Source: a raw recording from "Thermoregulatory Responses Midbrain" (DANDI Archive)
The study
Larval zebrafish, presumably head-fixed, are warmed by a laser whose power follows a random wave, while two-photon microscopy records neuronal calcium plane by plane and the tail is tracked. The collection concerns thermoregulatory responses in the midbrain.

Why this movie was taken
It is one of many such recordings, not chosen for what it shows. The fish is 7 days old, mitfa-/-, with nuclear GCaMP6s in neurons (elavl3:H2B); each dot is a nucleus, brighter when calcium rises. A vglut2a-mCherry channel exists but is not shown. The field is labelled dorsal midbrain and can include adjoining cerebellum and hindbrain. Left: fluorescence. Right: rise above each pixel's 30th percentile, scaled by photon noise; speckle is noise, and movement or focus drift can show. One horizontal plane, 1.04 µm pixels, 0-490.3 s, 168 frames of about 2.9 s (7 raw frames averaged), so fast events are blurred. Rigid drift correction only; no bleaching correction; first seconds may reflect scan onset. Temperature starts at 22.2 °C, reaches 26.5 by 25 s, then varies between 25.2 and 28.5, with peaks near 175, 300 and 385 s and lows near 50 and 230 s. Tail movement is rare: mainly 120-140 s, briefly 40-50, 300-310, 340-350 and 380-390 s.

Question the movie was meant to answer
Does activity of neurons in this plane change with temperature or tail movement, and if so where and when?

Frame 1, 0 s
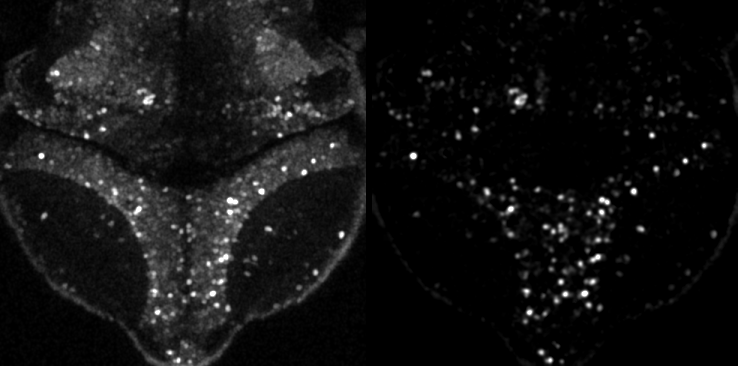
This is the brain of a 7-day-old zebrafish larva, apparently with the head end toward the narrow tip. Densely packed periventricular neurons of the two tectal lobes meet along the midline and diverge caudally. They border large, nucleus-poor neuropils, where their dendrites are known to receive retinal input; the few nuclei within are probably superficial interneurons. Nuclear GCaMP6s reports nothing from those dendrites. Behind a dark cleft lies cerebellum with adjoining hindbrain, where the dense lateral fields are probably granule cells. In other larval work, warmth sensed largely through trigeminal neurons is relayed to hindbrain circuits that adjust swimming. This experiment asks whether neurons here follow temperature, tail movement or neither. The nuclear indicator follows spiking indirectly and slowly, so individual spikes are not resolved.

At 22.2 °C, just as warming starts, activity appears sparse but widespread: scattered tectal nuclei stand above their own low levels, most densely near the midline. Caudal to the tectum, a tight cluster is raised on one side, without an equally strong counterpart opposite. These signals could be ongoing spontaneous firing or a response to scan onset; unbleached, cooler indicator may also inflate them. One frame cannot link any of these cells to heat, and no tail movement is reported yet.

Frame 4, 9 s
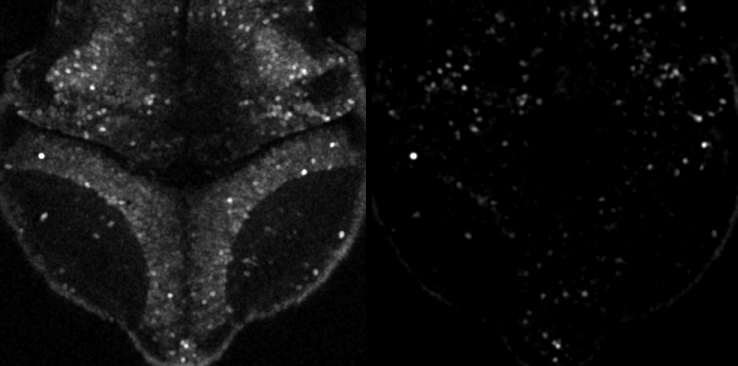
Activity moves out of the tectum and into the hindbrain as the fish starts to warm. Periventricular tectal neurons fall almost together: most are clearly dimmer by 3 s and near their own low levels by 9 s. A shared decay like this favours one population burst at or just before recording began over independent spontaneous firing. The burst was probably a visual or startle-like response to the scanning laser switching on, followed by slow calcium clearance and indicator decay. A few cells hold out, notably one lateral tectal neuron that stays strongly raised. The one-sided cluster behind the tectum also fades.

By 9 s many nuclei in the lateral cerebellar fields, probably granule cells, and farther caudally in the hindbrain brighten on both sides. Bleaching or warming-induced dimming of GCaMP cannot produce this rise. It coincides with the temperature climb without reported tail movement, so early thermal drive is plausible, but a delayed onset response is too; later warm peaks must decide.

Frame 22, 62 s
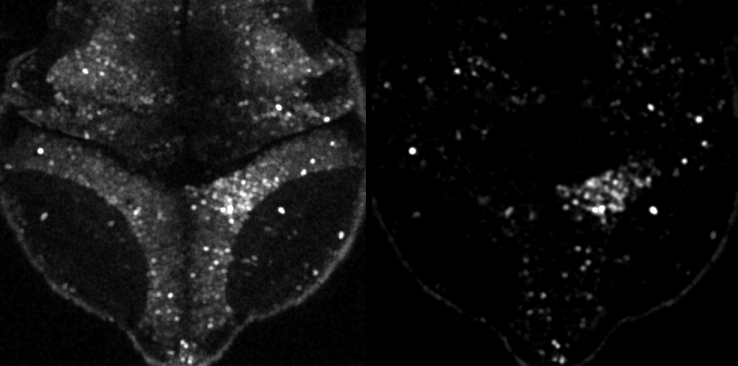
A compact group of tectal neurons on one side fires together at 62 s, after two other kinds of activity. While the fish warms to 26.5 °C, scattered neurons along the neuropil border and rostral midline of both lobes fire at 18-29 s, then are mostly quiet by 35 s as it cools. Some of the same cells fire again from 56 s, as temperature climbs from 25.2 to 26.4 °C. Activity in two warming phases, separated by silence in the cooling between them, suggests thermal drive, though spontaneous firing is not excluded.

At 47 s, within the brief tail movement, medial hindbrain or cerebellar neurons switch on together on both sides, and a caudomedial tectal patch rises faintly. By 53 s mainly a one-sided band remains, and it fades by 56 s. Temperature is then near its low, so motor command or feedback is likelier than warmth.

The 62 s tectal group, near baseline at 53 s, fills a contiguous caudomedial patch across the midline from that band. A neighbouring neuropil neuron joins in, suggesting shared local input. Spontaneous tectal assemblies in other larvae are similarly compact [PMC6021757]. The burst coincides with a small warm peak, but warming of the whole fish would not by itself select one patch.

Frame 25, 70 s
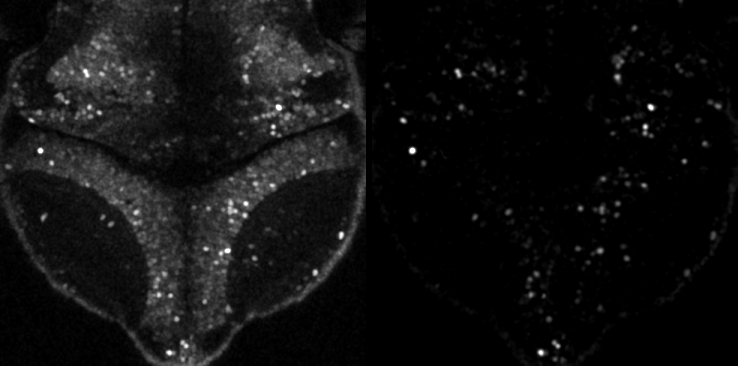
The tectal assembly falls silent as a unit, and no neighbouring patch takes over. Its nuclei are still raised at 65 s, mostly dim by 68 s and near their own low levels at 70 s, apart from a scattered few. This fits one brief shared burst followed by slow nuclear calcium clearance, because continued firing would have held the signal up. The neuropil neuron that joined in fades over the same seconds, which strengthens the case for common input or mutual connection. No tail movement is reported here. Temperature has passed a small peak near 60 s and is falling from 26.3 to 25.6 °C, so cooling could have helped end the burst, but a self-ending spontaneous event remains as likely.

Across the cleft, small groups of cerebellar or hindbrain neurons brighten gradually from 65 to 70 s, including a few beside a neuron that was already active. They rise while the fish cools, so warming cannot be their cause. The persistently bright lateral tectal neuron stays raised throughout, so its activity appears independent of the assembly.

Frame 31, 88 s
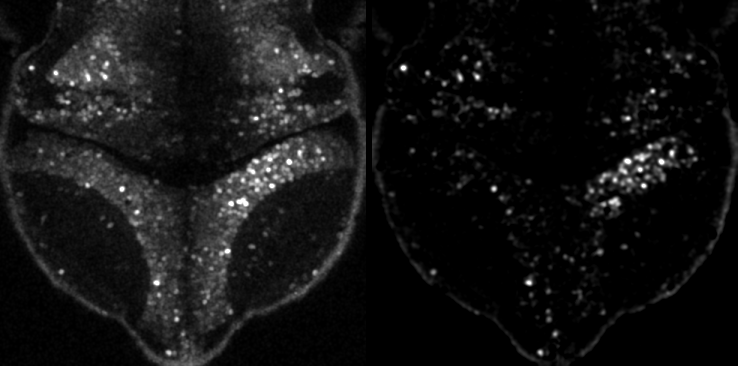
As the fish warms from 25.6 to 27.1 °C, tectal neurons fire in two steps: first scattered rostral and neuropil-border cells, then a dense assembly in the lobe that burst at 62 s. After quiet at 73-76 s, rostromedial neurons rise at 79-85 s, most numerously in that lobe but with clear border cells opposite, and the rise coincides with warming. Several of these cells were also active in the two earlier warming phases, which strengthens a thermal link.

The caudolateral neurons of the one lobe are faint at 85 s, then fire densely at 88 s, just after the 27.1 °C peak. The first group may have recruited the second, or warmth may have made a local assembly more excitable; 2.9 s sampling cannot decide. Warming alone should not pick one side, and no tail movement is reported.

From 85 s the brain probably shifts in focus: the skin outline brightens and the cerebellar nuclei change on both sides. The long-bright lateral neuron's disappearance, and cerebellar changes, are therefore not evidence of altered firing. The dense, one-sided tectal patch is harder to explain that way.

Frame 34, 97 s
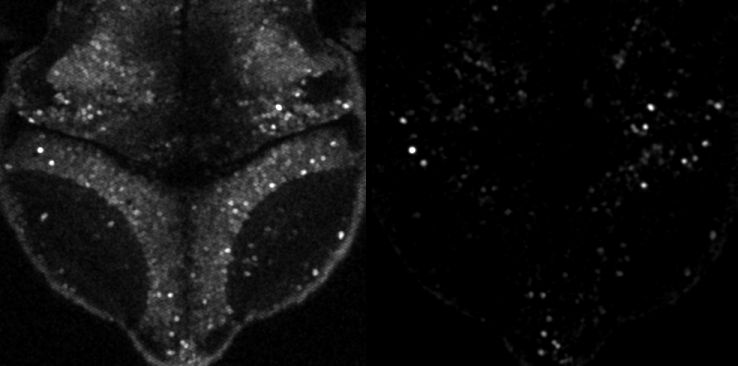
The caudolateral tectal assembly ends its burst without recruiting the opposite lobe or passing activity on to another patch. Its nuclei are still clearly raised together at 91 s, weak by 94 s and mostly near their own low levels by 97 s. That steady fall suggests firing largely stopped around 88-91 s and nuclear calcium then cleared, much as after the 62 s burst. One neuron at the patch's neuropil edge stays bright throughout, so it probably keeps firing longer than its neighbours.

The brain apparently shifts between two depths here, with 88 and 94 s resembling each other and 91 and 97 s the other pair. The assembly fades across both depths, so its decline is real. The long-active lateral neuron in the other lobe returns at 91 and 97 s, supporting loss of focus rather than silence. The cerebellar cells that come and go with it show no reliable response. No tail movement is reported. The scattered border cells also fall as temperature drops from 27.1 to 26.2 °C, so cooling and a self-limiting network shutdown are both possible ends to the burst.

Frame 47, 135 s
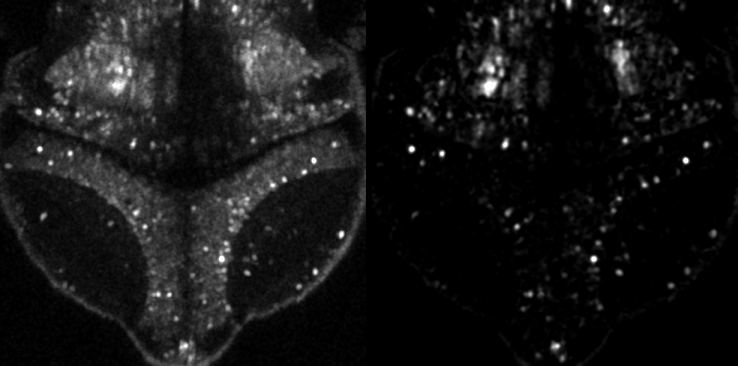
Neurons in one tectal lobe and in the medial hindbrain or cerebellum become strongly active during the fish's main bout of tail movement. Before it, activity is mostly sparse through 123 s, apart from moderate border-cell firing in both tectal lobes around 106-117 s, near 27 °C. At 126 s a medial group in one lobe fires together while medial hindbrain neurons rise faintly on both sides, more clearly on one. By 135 s the tectal group is mostly dim, except for one neuron by the neuropil, whereas hindbrain signal has grown several-fold on both sides.

These hindbrain neurons lie where activity also rose with the movement at 47 s, so a motor command or movement-feedback role is now better supported. Smeared nuclei at 135 s mean that movement may exaggerate the size and spread, but nuclei are still distinct in the first rise at 126-129 s. Tectal assemblies can accompany tail movements in other larvae [PMC6021757], so the tectal burst may be motor-linked, yet similar ones occurred here without reported movement. Temperature changes little, between 26.3 and 26.7 °C, so it is a poor explanation for the hindbrain surge.

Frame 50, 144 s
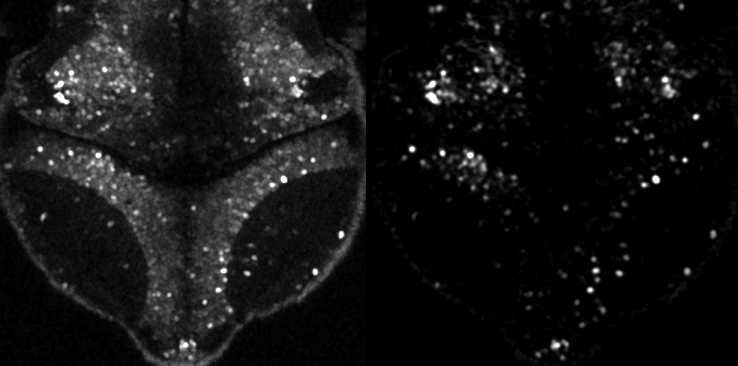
The medial hindbrain or cerebellar neurons stop firing as the main tail-movement bout ends near 140 s. Their signal is strongest around 138 s, still bright at 141 s and only about a third as strong by 144 s. That fits firing linked to swimming, as motor command or feedback, followed by nuclear calcium clearance. Sharper nuclei at 138-141 s are raised on both sides, so the bilateral activity at 135 s is real, though one side remains stronger.

As this group fades, a lateral cluster on the stronger side keeps growing from 138 s to 144 s, with a smaller counterpart opposite. Focus is steady over these frames, so its later peak is probably a genuine delayed or prolonged response to the swim.

Across the cleft, a caudolateral tectal assembly, undetectable at 138 s, is faint at 141 s and denser at 144 s, in the lobe that had not burst before. Its one-sided, contiguous recruitment resembles earlier bursts. Temperature is falling to 25.7 °C, so warming cannot explain it; self-motion or spontaneous firing could.

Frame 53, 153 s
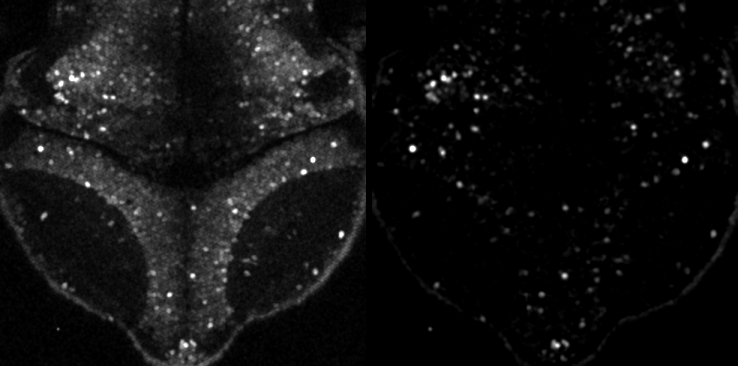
The caudolateral tectal assembly shuts down within seconds and recruits neither the opposite lobe nor a neighbouring patch. Its nuclei, dense at 144 s, are already much dimmer at 147 s in the same focal depth, so the decline is real. Firing probably stopped around 144 s and calcium then cleared, as in earlier bursts. The assembly rose after the tail bout and ended without another reported movement, so self-motion may have triggered it but clearly did not sustain it.

Many cerebellar or hindbrain neurons also dim between 144 and 147 s, in keeping with activity winding down after swimming. The one-sided lateral cluster instead stays bright at 147 s and partly at 153 s, outlasting both the bout and the tectal burst. That suggests continued firing, perhaps a persistent post-swim state. Temperature is near a low of 25.7 °C, so warmth cannot be holding it up, although cooling could contribute.

From 150 s the brain shifts depth again, with a brighter skin outline, so neither the newly bright nuclear pair nor the loss of the opposite cluster demonstrates altered firing.

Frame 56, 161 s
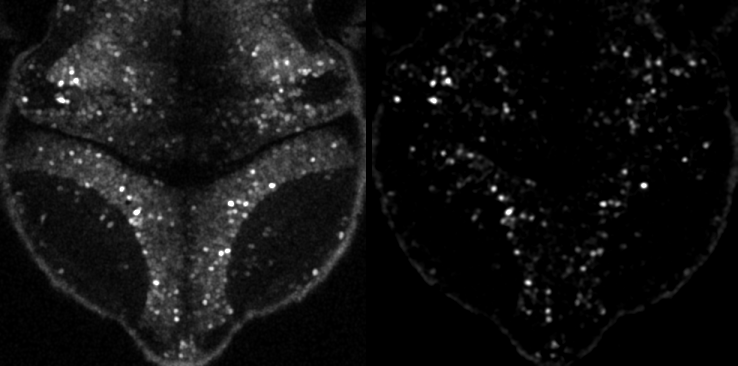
Tectal neurons in both lobes become active together as the fish warms fast, from 25.9 °C at 150 s to 27.9 °C at 160 s. Isolated nuclei begin to brighten at 156 s, and by 159 s many more are raised at the rostral end and along the neuropil border of each lobe. This spread is credible because the depth still broadly matches 153 s; part of the further increase at 161 s may come from refocusing. The active cells are interspersed with quiet neighbours, so a shared input reaching selected cells is more likely than a local assembly.

Many are the same cells that fired during the earlier warming phases near 20, 60 and 82 s, and no tail movement is reported. A thermal input to this scattered population is therefore the leading explanation; arousal, or light from the heating laser, could also rise with warming.

The lateral cerebellar or hindbrain cluster remains active through 159 s, and bright cells persist there at 161 s despite the shift. Its activity outlasts the tail bout by about 20 s, weakening simple movement feedback but not a lingering post-swim state.

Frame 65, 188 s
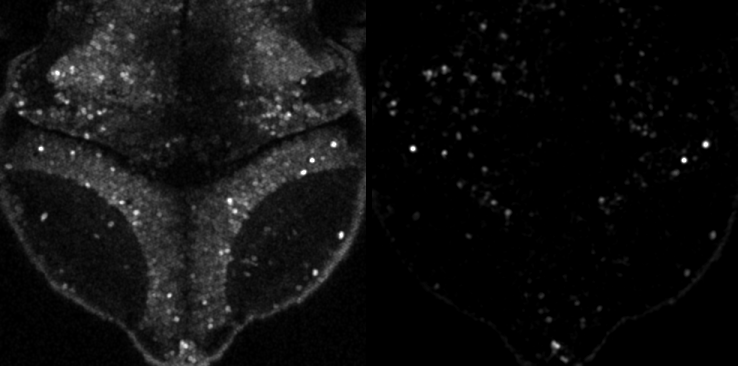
Tectal neurons in both lobes reach their shared peak of activity late in the warming and fall silent as the fish begins to cool. Rostral periventricular and border nuclei are densest at 164-167 s, when temperature has just reached 28.2 °C. They are sparser at 173-179 s around the 28.5 °C maximum and mostly dim by 188 s, when it has dropped to about 27.2 °C. Because nuclear calcium lags spiking, most of this firing preceded the maximum. The same scattered population fired during each earlier warming phase, which fits sensitivity to rising temperature with some response to warmth itself. An arousal-related episode remains possible; no tail movement is reported.

A few lateral tectal neurons in both lobes instead stay bright through 188 s, so they may fire tonically; continued cooling can test this. Small local groups flicker on at 179 s in one lobe and 182 s in the other, resembling weak spontaneous assemblies.

The lateral cerebellar or hindbrain cluster largely fades by 170 s while the fish is still near its warmest, so it is not driven by warmth, although refocusing may contribute.

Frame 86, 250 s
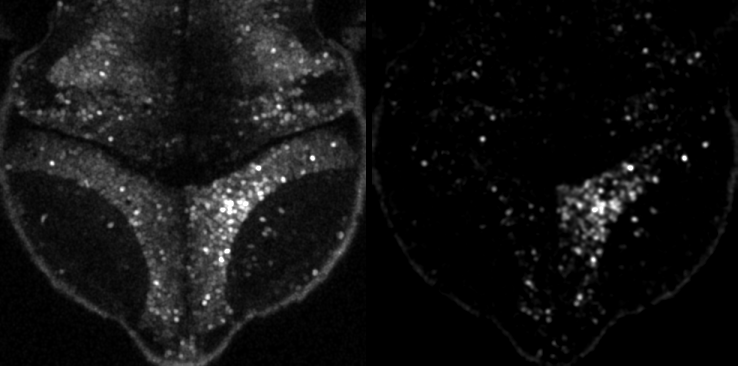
One tectal lobe fires two assemblies in succession, while the opposite lobe stays almost silent until the end. As the fish cools toward 25.2 °C, the scattered border cells go quiet in both lobes, which fits the thermal link. Yet a caudolateral assembly builds from about 217 s, peaks near 223 s and spreads weakly toward the midline by 229 s, so this kind of burst needs no warming.

As temperature climbs again to 27.6 °C, the same caudolateral patch fires at 244 s. By 250 s activity fills the caudomedial layer, recruiting nearly a third of the lobe's visible neurons and stopping sharply at the midline. Refocusing cannot explain so sharp a border. The order suggests local excitation spreading from lateral to medial, perhaps made easier by warming. Scattered border cells in both lobes are also active at 247-250 s, as in earlier warm phases. No tail movement is reported.

A few lateral tectal neurons stay bright through the cooling, favouring tonic firing over tracking of warmth. In the cerebellum or hindbrain, a few cells flare on one side from about 208 s and are largely dim by 241 s, so they fire mainly during cooling.

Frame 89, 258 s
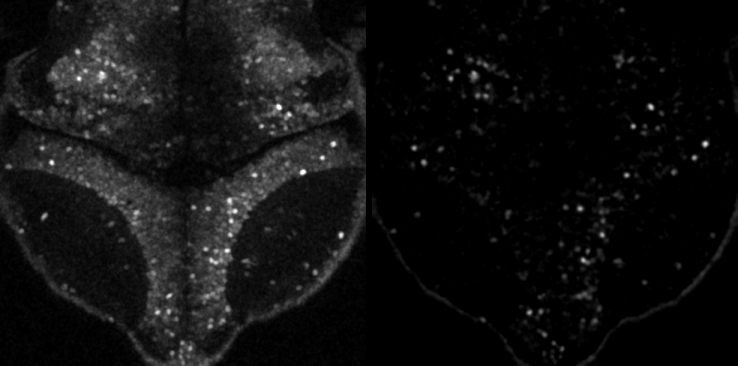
The caudomedial tectal assembly shuts off within about 8 s, again without spreading across the midline. Its nuclei are already much dimmer at 252 s, sparse at 255 s and mostly near their own low levels by 258 s. The brain appears to alternate between two depths, but the signal falls within each matching pair (250 and 255 s, 252 and 258 s), so the decline is real. Temperature holds at 27.6 °C until 255 s, so the burst ends before the fish cools; inhibition or synaptic fatigue could end it, though neither is visible here.

Scattered cells along the neuropil border, in both lobes, outlast the midline cells and stay active through 255 s. They behave like the border cells of earlier warm phases, so they probably follow temperature rather than the assembly.

Across the cleft, a small cerebellar or hindbrain group on the side opposite the burst is more active at 258 s than at 252 s, at similar depth. Its rise accompanies the start of cooling, without reported tail movement, so warming cannot explain it.

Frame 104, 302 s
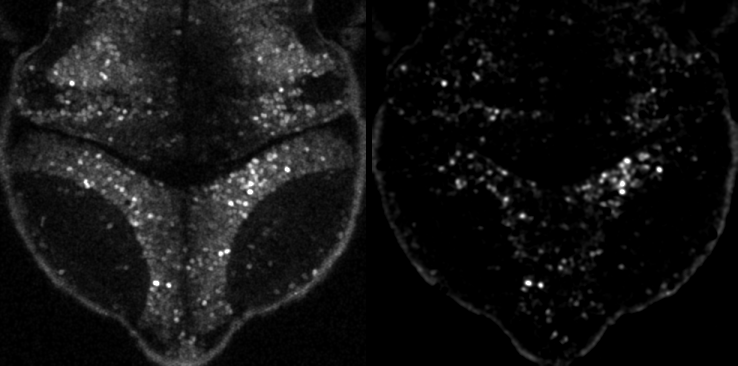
The tectum stays mostly quiet while temperature is nearly flat, then becomes active in both lobes as it climbs quickly to its 28.3 °C peak at 300 s. From 264 to 285 s, between 26.6 and 27.1 °C, only scattered neurons are raised. A small cluster along one neuropil border fires at 288 s, and at 291 s a caudal assembly fires in the opposite lobe; both fade by 294 s and are probably spontaneous.

The climb from 27.0 to 28.3 °C takes only 10 s, and scattered border cells in both lobes rise with it from 297 s, before the reported movement. The quiet that precedes it therefore fits a population sensitive to rising temperature.

By 302 s a dense caudolateral patch is strongly active in the lobe and region that fired at 88 s, with sparser activity opposite. The depth resembles that of 297 s, when the patch was absent, so its onset is real. Peak warmth, the start of the 300-310 s tail movement and spontaneous firing remain possible triggers.

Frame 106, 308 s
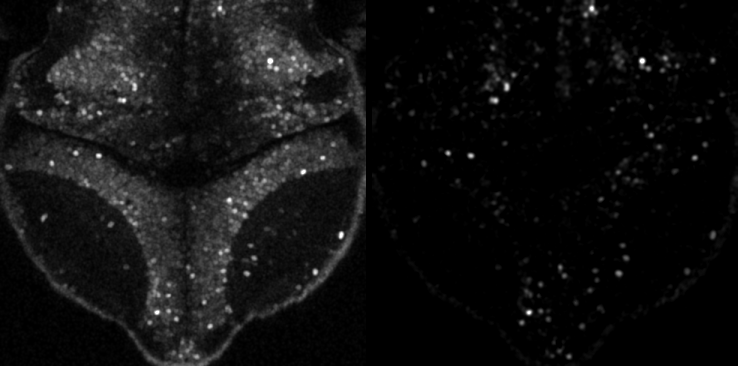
The caudolateral tectal assembly winds down as the fish starts to cool, within the reported 300-310 s movement period. Its nuclei remain raised together at 305 s but are mostly dim by 308 s. Refocusing may account for some of the first drop and for the loss of sparse activity in the opposite lobe. The later fall occurs at a similar depth, so it more likely reflects calcium clearance after a brief burst. Temperature drops from 28.3 to about 27 °C over these seconds, so the fading of scattered border cells in both lobes again follows cooling.

Across the cleft, a band of cerebellar or hindbrain neurons on the same side is active at 305 s, then largely fades except for one strong cell. By 308 s a compact medial group on the other side is brighter, in the region active during the earlier tail bouts but far weaker than at 138 s. Cells along the hindbrain midline also rise at 305-308 s. These fit motor commands or feedback for a short movement, although 2.9 s sampling leaves the order tentative.

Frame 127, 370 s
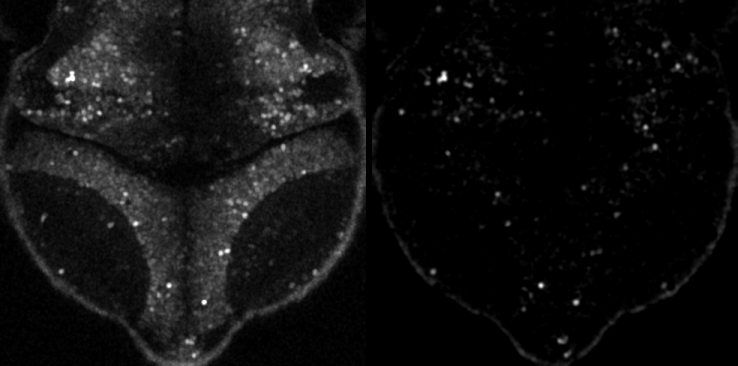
A lateral cerebellar or hindbrain cluster fires at successive temperature lows, while tectal neurons in both lobes fire at the warm peak between them. The cluster is raised on both sides at 314-317 s as the fish cools to 26.4 °C, and mostly fades by 329 s.

From 329 s scattered rostral and border neurons fire in the tectum, first in one lobe and by 332-335 s in both. They are mostly dim by 341 s. Temperature peaks at 27.8 °C near 330 s with no reported movement, so this is another activation of the scattered population by warmth, not a one-sided assembly.

The lateral cluster rises again from 344 to 349 s, with weaker activity opposite, and largely the same cells as at 317 s take part. Matching depths at 341 and 346 s show that the onset is real. It falls within the 340-350 s tail movement, but temperature also reaches a low of 25.8 °C at 350 s. A weaker return at 364-370 s accompanies another low, near 25.9 °C, without reported movement. Cooling is therefore a candidate alongside a post-swim state, and warm drive is not. A faint caudomedial tectal group at 364 s is probably spontaneous.

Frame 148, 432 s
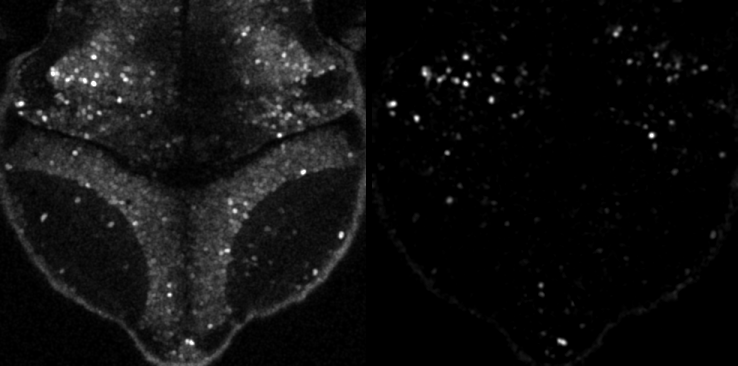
Tectal neurons in both lobes become active as the fish warms from 25.9 °C at 370 s to 28.1 °C at 385 s, and most fade again by 399 s. At 382 s, a compact medial group stands out in one lobe among scattered cells on both sides; at 385-390 s border and rostral cells are active in each. A brief tail movement overlaps, but the same population fired at 250 and 332 s without one, so warming is the more consistent cause. A few medial cells brighten again at 423 s, at a smaller peak of 27.2 °C.

In the hindbrain or cerebellum, two lateral groups behave oppositely. On one side, a row of cells fires at 379-388 s, during the steepest warming. On the other, the cluster still raised at 370-376 s goes dim by 382 s, then fires strongly at 432 s, near a low of 26.2 °C and without reported movement. Refocusing is unlikely to explain that, because the similar depth at 426 s lacks it. Cooling now explains this cluster better than swimming does, though spontaneous firing remains possible.

Hindbrain midline cells rise at 385-390 s, as in the 300-310 s movement, which suggests a swim-related role.

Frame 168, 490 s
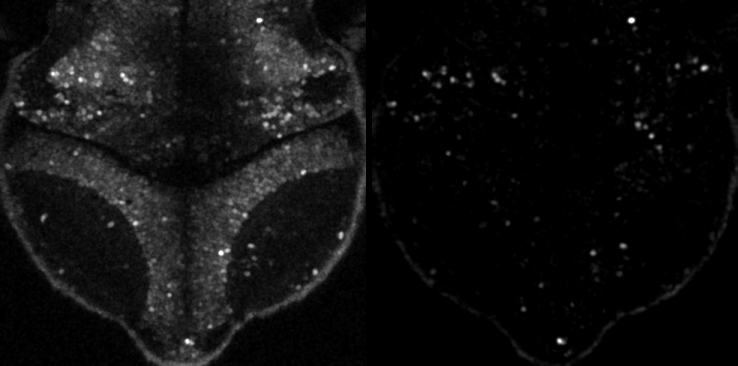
The last minute repeats the opposite thermal patterns of tectum and lateral hindbrain, all without reported tail movement. As temperature rises from 26.2 °C at 435 s to 27.4 °C at 445 s, scattered tectal neurons become active. At 449 s a caudomedial assembly then fires along one lobe's neuropil border, while a compact lateral group fires in the other. Both have largely faded by 455-461 s as the fish cools. The nearly coincident start suggests a shared, probably thermal input, although the dense one-sided part still looks like a local assembly.

The lateral cerebellar or hindbrain cluster, strong at 432 s, flares again on the same side at 461 s, when temperature is back to 26.3 °C, and largely the same cells take part. It is sparse by 470 s, and a few of its cells are bright at 490 s.

The last warming, to 27.3 °C near 480 s, evokes only weak tectal activity, so responses to small rises are not reliable, and bleaching may hide some. A neighbouring pair at one neuropil border is bright at 478-490 s, suggesting longer firing, and a faint caudolateral patch appears at 487 s.

